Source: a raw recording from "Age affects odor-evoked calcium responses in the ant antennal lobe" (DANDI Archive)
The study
The authors use volumetric two-photon calcium imaging in living clonal raider ants (Ooceraea biroi) to compare odour coding in the antennal lobe of young, nurse-like workers (about two weeks old) and older, forager-like workers (about two months old). Ants receive five general odorants or two alarm pheromones, at 3% or 48% in paraffin oil, or the solvent.

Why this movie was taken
It is one of many trials in that collection, not chosen for what it shows. A 61-day-old worker receives 3% 3-hexanone, a general odorant, triggered from 2.4 to 7.4 s. GCaMP6s in Orco-positive olfactory sensory neurons reports calcium in their axons in the glomeruli. Right antennal lobe; up is lateral, right is anterior, though the picture may be rotated or mirrored. Top row: mean of 4 planes, 25-70 µm deep; bottom row: mean of 4 planes, 85-130 µm. Left: fluorescence; right: dF/F against the first 3 volumes (dark grey no change, brighter a rise, darker a fall). 40 volumes, 1.21 s apart, 0 to 47.18 s; 0.385 µm per pixel. Glomeruli outside these planes are missed. Planes are aligned in x and y only, so depth shifts can cause flicker or mottling; bleaching is uncorrected.

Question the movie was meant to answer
Does calcium in the sensory axons change around the odour period in this older ant, and if so where, when and for how long?

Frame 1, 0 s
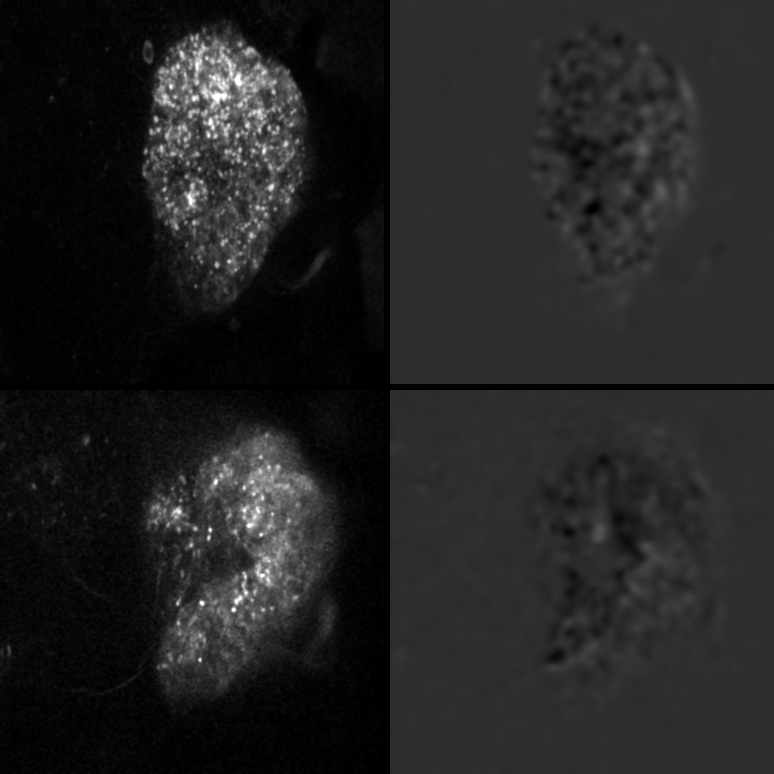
The right antennal lobe of this 61-day-old worker is at rest, about 2.4 s before the odour trigger. It is the first relay for smell: sensory neurons in the antenna send axons here, and in insects generally those expressing the same receptor converge on one glomerulus, where they synapse onto projection neurons and local interneurons. GCaMP6s is in the Orco-positive sensory axons only, so the signal reports input to the lobe, not its output. When 3-hexanone opens receptor-Orco channels, spikes should reach the terminals and admit calcium through voltage-gated channels; the trial asks which glomeruli this recruits, and for how long.

Resting fluorescence already outlines the axon terminals. They fill the shallow planes with dense puncta, probably varicosities or concentrated indicator, while in the deeper planes they form a curved rind around a dim core, likely unlabelled interneuron and projection neuron processes or tracts. Brightness here reflects how much indicator and axon is present as well as calcium, so bright patches need not be active.

No glomerulus stands out as active. The dF/F shows only fine mottling, slightly below baseline in places and with thin paired edges, more like small depth shifts than calcium; this volume is also part of its own baseline.

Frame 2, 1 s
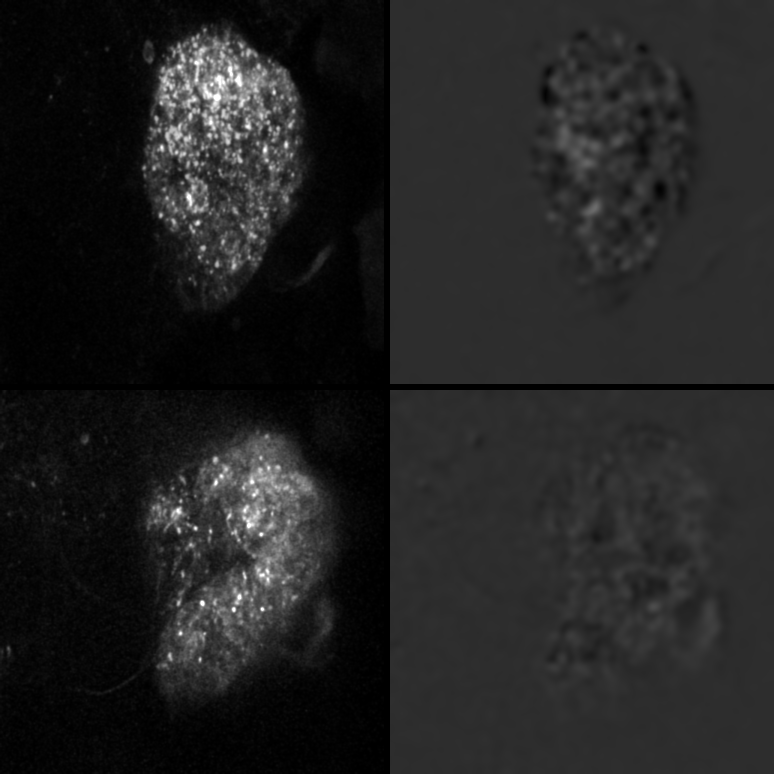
The sensory axons are still at rest, about 1.2 s before the odour trigger, and no glomerulus has switched on. In the shallow planes the mottling has partly reversed: a cluster of terminals that sat below baseline one volume ago is now slightly above it, while the rim that was faintly bright has turned dark. Because both volumes belong to the same three-volume baseline, a dip in one tends to appear as a rise in another. The paired change at the rim fits the lobe moving slightly in depth, perhaps with haemolymph pulsation or muscle movement, bringing different varicosities into focus.

Spontaneous firing is known in insect olfactory neurons and could add a little to the brighter cluster, but one volume cannot separate it from movement. The deeper terminals are closer to baseline than before, so nothing lobe-wide is happening. An odour response should exceed this flicker, fill a glomerulus-sized patch and persist across volumes.

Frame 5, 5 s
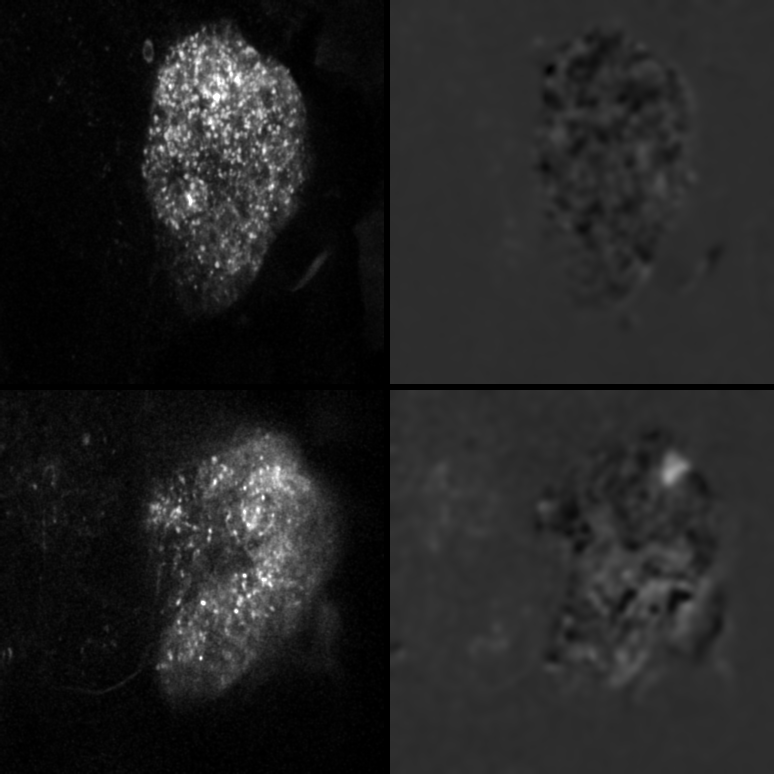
The sensory axons of one deep glomerulus have probably begun responding to 3-hexanone. A compact, roughly glomerulus-sized patch near the lateral edge of the lobe is clearly above baseline, and the raw fluorescence there has risen too. It was absent in the volume about 1.2 s after the trigger and appears about 2.4 s after it. Odour travel to the antenna and the slow rise of GCaMP6s could both contribute to that lag. Filling one patch and sparing its neighbours fits convergence of axons carrying one receptor, with spikes opening calcium channels in their terminals.

The lobe also moved: elsewhere in the deep planes, puncta changed and streaks of rise lie beside streaks of fall, as a depth shift would produce. These are not convincing responses, and movement could have altered the patch's amplitude. Shallow terminals show only mottling, mostly below baseline. Persistence over the next volumes would strengthen the case for an odour response.

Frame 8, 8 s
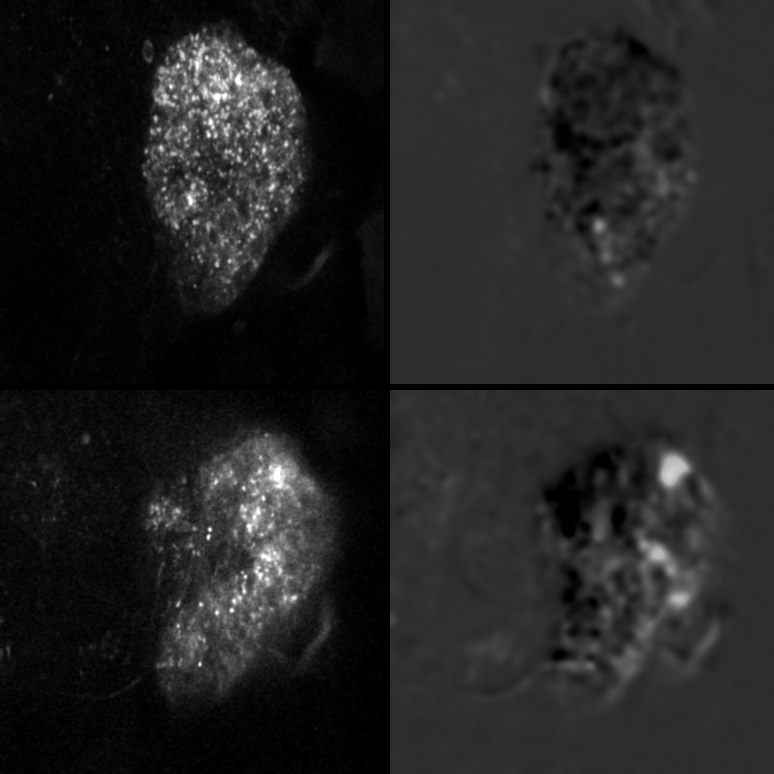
The axons of the lateral deep glomerulus are responding in a sustained way, which makes an odour-driven calcium rise much more likely. Their fluorescence, about 60% above baseline at 4.8 s, climbs to about 95% by 6 s and levels off near 105-110% through 8.5 s, about 1.1 s after the trigger ended, always in the same place and outline. The same place rose similarly in another 3-hexanone trial of this ant and stayed flat during ethylpyrazine, so activation of a receptor class that detects 3-hexanone explains it better than movement. Persistence after the trigger could reflect lingering odour, slow calcium clearance or slow GCaMP6s decay.

Two weaker foci in the deep anterior rind emerge by 6 s, at about 40%, and reach about 70% by 8.5 s. They could be additional, slower-rising glomeruli, but depth movement confounds them: at 8.5 s the posterior-lateral deep terminals fall sharply, and a fibre beside the lobe comes into focus. That fall should not be read as inhibition. In the shallow planes, most terminals stay at or below baseline, but a small group near the medial tip rises by about 45% by 7.3 s; it is a possible responder that movement could also produce.

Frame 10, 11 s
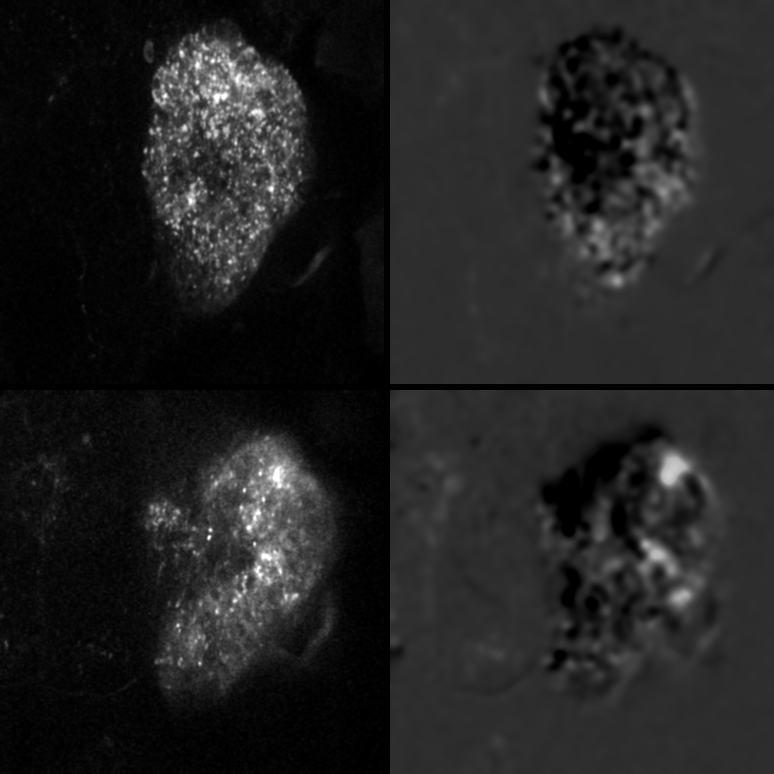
The axons of the lateral deep glomerulus hold raised calcium at essentially full strength 3.5 s after the odour trigger ended. Their fluorescence stays about 105-110% above baseline, with only a few percent lost between 9.7 and 10.9 s while the neighbouring rim darkens through movement, so fading has not begun. GCaMP6 indicators release calcium at about 1 to 5 per second at 20 °C (PMC5138832), too fast for indicator decay alone to give a plateau this long; lingering odour, continued firing or slow removal of calcium from the terminals is more likely.

The two anterior deep foci also persist, which strengthens the case that they are responding glomeruli. However, they dim and blur at 9.7 s and sharpen again at 10.9 s, as the posterior dark areas shrink and then expand, so their amplitude is partly tied to depth movement. The more medial focus swings further than the other.

In the shallow planes, posterior-lateral terminals fall while medial and anterior ones rise in a fine, punctate mottle. This opposed pattern suggests tilt or depth shift rather than inhibition and recruitment, and it now engulfs the small medial group that had risen earlier.

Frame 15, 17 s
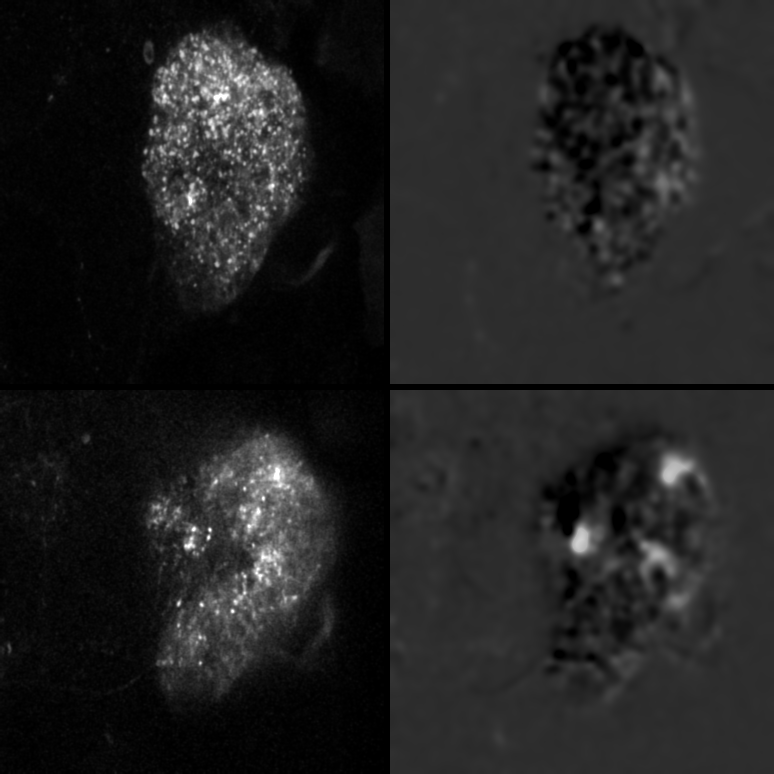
A previously quiet group of posterior deep terminals probably becomes active late, well after the odour. A compact patch beside the small posterior cluster appears at 15.7 s, about 65% above baseline, and more than doubles to about 140% at 16.9 s, 8.3 to 9.5 s after the trigger ended. In raw fluorescence several puncta brighten beside a neighbouring pair that stays unchanged, and the rest of the lobe barely moves between these volumes, so a focus shift explains the onset poorly. GCaMP6s decay cannot explain a fresh rise either. A spontaneous burst is more likely than a delayed odour response, because terminals at the same place also switched on late in a trial of this ant with another odorant, ethylpyrazine.

The lateral glomerulus is starting to lose calcium: its rise, about 110% at 12.1 s, is down to roughly 75-90% at 15.7 to 16.9 s. Falling odour concentration or calcium extrusion would fit. Of the two anterior foci, the more medial drops sharply at 13.3 s and recovers in part, while the other holds at about 50-60%. Shallow terminals drift back toward baseline as the opposed mottle softens.

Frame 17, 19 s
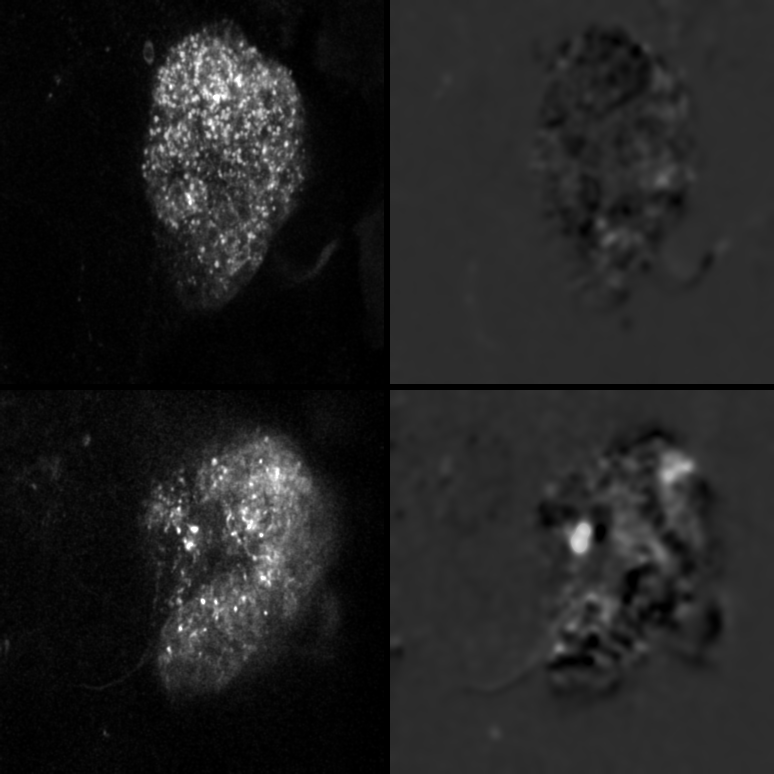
The posterior deep terminals are still active about 12 s after the trigger ended, and a sudden movement now tests which other signals were calcium. Between 18.1 and 19.4 s the lobe shifts in depth: a fibre beyond its medial edge sharpens, the deep puncta rearrange, and most posterior-lateral dark areas fade. Shallow terminals return close to baseline in the same volume, which supports reading their earlier falls as displacement rather than inhibition.

The posterior patch survives this shift, bright and slightly elongated, so a late calcium rise remains likely. The dark spot now beside it marks a neighbouring pair of puncta that has left the imaged planes; these terminals were separate from the active ones, so their loss does not account for the patch. The lateral patch also stays in place but falls from about 77% to 64% above baseline; one volume cannot separate calcium clearance from defocus.

The anterior foci, steady at 18.1 s, blur into a faint diffuse streak. The more medial one disappears, so focus probably contributed much of its signal, whereas the other keeps about 30%, which leaves it a plausible responding glomerulus.

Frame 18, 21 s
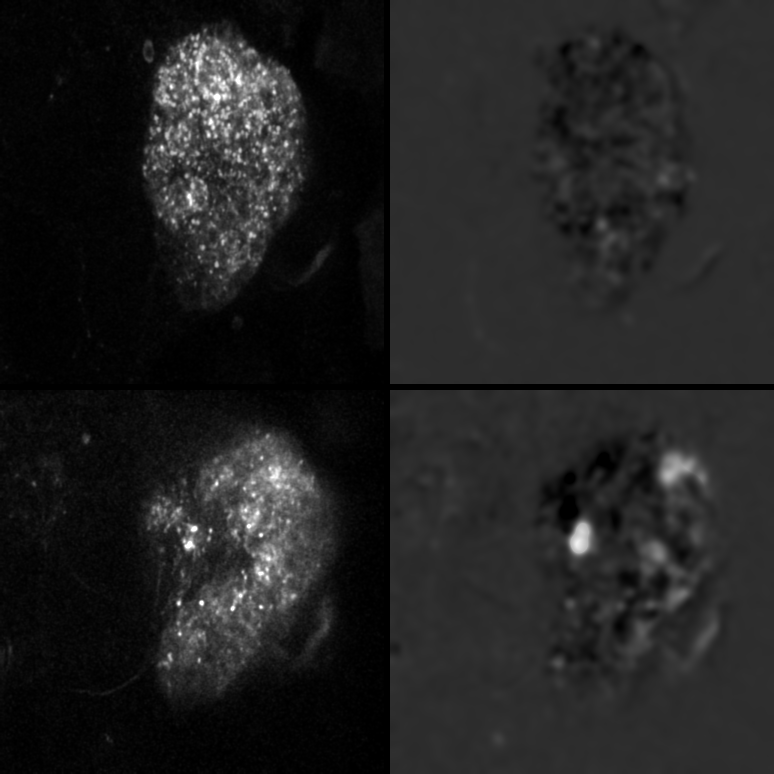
The axons of the lateral glomerulus and the posterior deep terminals still hold raised calcium about 13 s after the trigger ended, through a second shift in depth. The lateral patch stays about 63% above baseline, the same as at 19.4 s and well below its peak, and only spreads slightly along the rim. It does not regain its 18.1 s level as the surrounding pattern returns, so its dimming was probably at least partly calcium clearance. Elevation this long after the odour is hard to attribute to GCaMP6s decay alone; residual odour or continued firing is possible, though a lasting focus offset could contribute.

The posterior patch keeps its outline while the puncta pair beside it comes back into focus and the dark areas on its lateral side deepen again. Its surroundings therefore change with movement more than it does, which favours real activity.

The two anterior foci sharpen again as a fibre just beyond the rind brightens, as at 8.5 s. The more medial one follows depth closely and remains uncertain; the other recovers to about 40%. Shallow terminals show only mottling.

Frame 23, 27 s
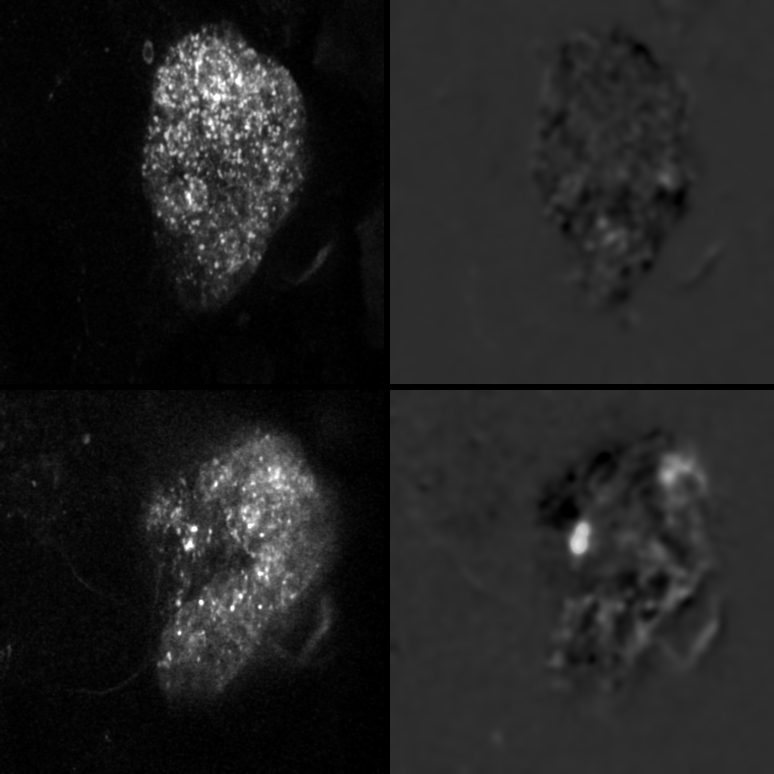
The posterior deep terminals stay strongly loaded but have passed their peak: their fluorescence falls slowly, from about 185% above baseline at 21.8 s to about 145% by 26.6 s, 11 s after they switched on. A brief spontaneous burst would normally fade within seconds, even with GCaMP6s, so this group is probably either still firing or clearing calcium unusually slowly. The patch stays sharply bounded while the mottle around it changes, which makes displacement a weaker explanation, though a dark area persists on its lateral side.

The lateral glomerulus remains above baseline about 19 s after the trigger ended, declining only slightly from about 60% to 53%. Its patch looks smaller at 23 s, as the anterior fibre darkens, but its mean signal hardly changes; the slow trend fits gradual calcium clearance.

Of the anterior foci, the more lateral is still clear at 24 s with the fibre faint, about 40% above baseline, yet weaker at 26.6 s with the fibre sharp, so its visibility does not simply follow the fibre. The other is close to baseline by then. Shallow terminals darken slightly and broadly at 22 to 25 s, then return nearer to baseline, fitting movement rather than inhibition.

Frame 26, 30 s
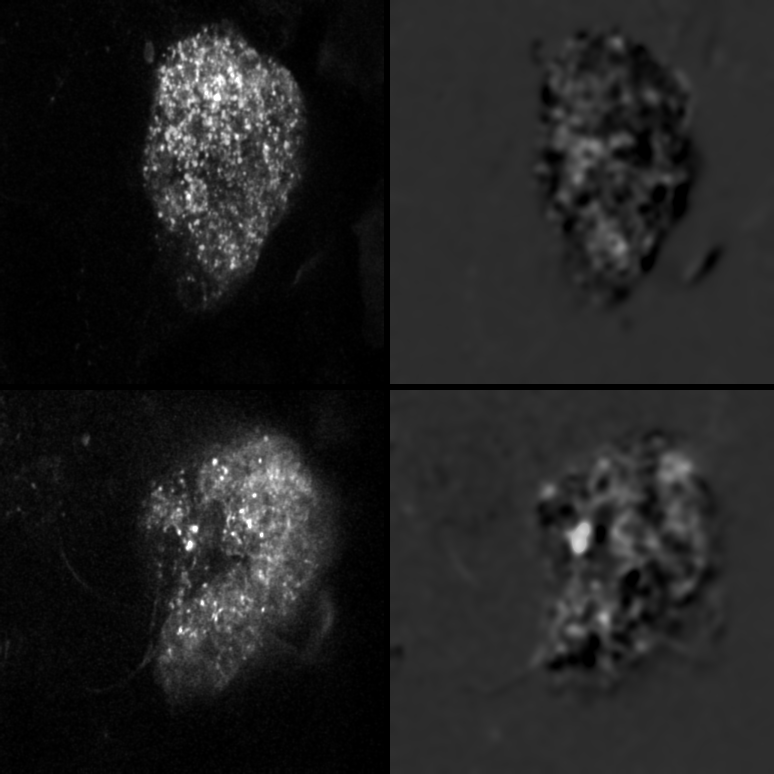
The lobe is moving more than it is signalling in this interval, while the posterior deep terminals keep their raised fluorescence, easing from about 155% to 135% above baseline. The deep terminals break into bright and dark mottle at 29 s, but the shallow ones only at 30.2 s. If planes are scanned from shallow to deep, this staggering could mean that the lobe shifted partway through one volume. Fibres outside the lobe change too, and the rises and falls are intermixed, so this is not a wave of recruitment or inhibition.

The posterior patch is now more than 14 s old and outlasts much of the dark area on its lateral side, which weakens the idea that the two are one displaced structure. The dark spot on its anterior side is the neighbouring pair of puncta leaving focus again, as at 19.4 s, and the active puncta hold their brightness through it.

The lateral patch is steady at 27.8 s, then drops from about 54% to 37% as the lobe shifts, so defocus probably contributes to this step, on top of slow calcium clearance. It remains above baseline about 23 s after the trigger ended. The anterior foci are no longer separable from the mottle.

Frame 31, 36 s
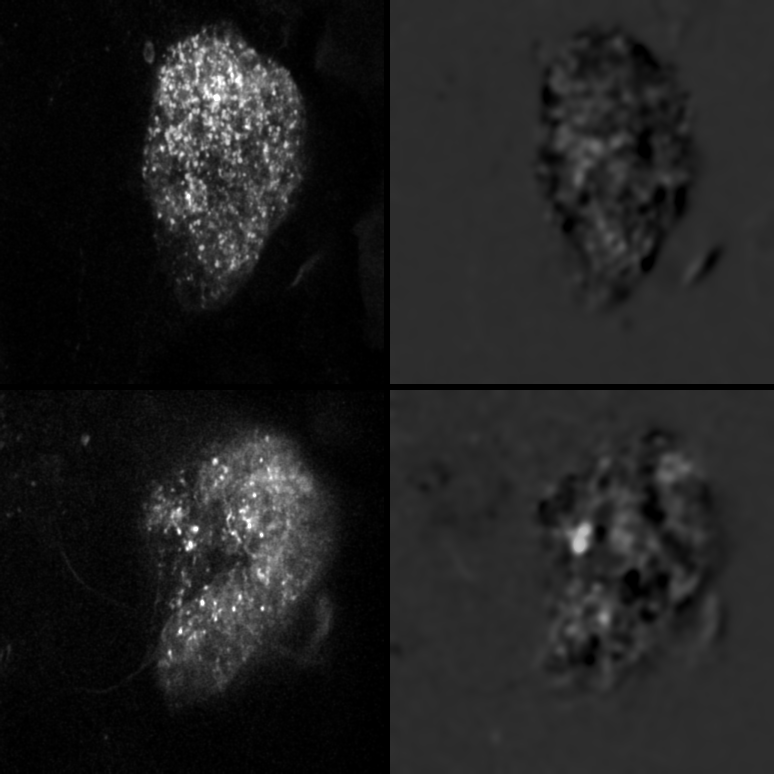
The lobe is being moved back and forth rather than newly activated. The deep mottle seen at 30.2 s weakens at 31.4 s, returns in nearly the same pattern at 32.7 s, then changes again as a fibre beyond the anterior rim brightens and fades. Axons of many receptor classes would be unlikely to switch on and off together in such intermixed spots, so a reversible shift, probably from muscle contraction or haemolymph pulsation, fits better.

The posterior terminals stay bright throughout, about 20 s after they first rose, though their mean rise slips from about 130% to 100%. Their signal resolves into two touching spots matching two very bright puncta in raw fluorescence, so the source may be a few large varicosities rather than a whole glomerulus. Their steady decline through reversing shifts fits calcium clearing slowly from these varicosities better than movement.

The lateral patch also keeps its place, but does not recover when the mottle eases at 31.4 s; it slides from about 30% to below 20% above baseline by 36.3 s, about 29 s after the trigger ended. Part of its loss is therefore lasting, as calcium clearance would give, although residual odour or a focus offset may still shape the tail. Shallow terminals show no convincing response.

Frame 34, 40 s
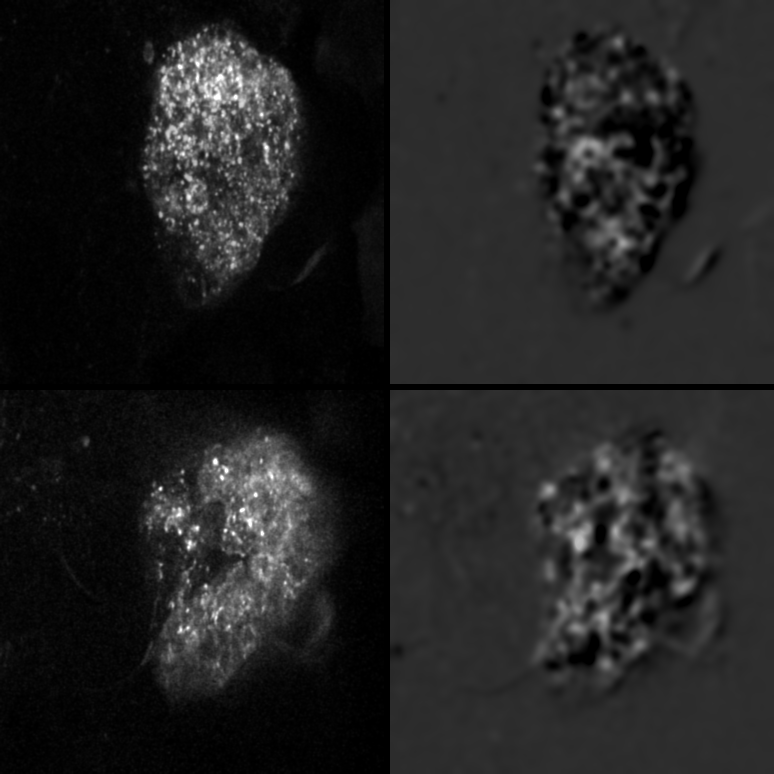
The lobe is sliding progressively to a new depth, and the posterior terminals stay loaded as it does so. Deep mottle builds from 37.5 s and the shallow mottle follows at 38.7 s, the same order as near 30 s; by 39.9 s both are strong, and the dim, weakly labelled gaps in the deep core look wider and sharper. Broad recruitment of receptor classes would not open these gaps, so different tissue has probably entered the imaged planes.

The posterior spots look smaller against this bright mottle, but their mean rise barely changes, staying at about 90-100% above baseline, and their two puncta lose only about a tenth of their brightness. Movement large enough to rearrange most of the lobe therefore alters this signal little. That favours calcium held in a few large varicosities, perhaps by continued firing, over varicosities merely passing through focus.

The lateral patch holds near 20% above baseline, but it merges with the mottle after 37.5 s, about 32 s after the trigger ended at the latest volume. At this amplitude it can no longer be told reliably from movement, so neither a continued response nor its end can be claimed. Shallow terminals show no convincing response.

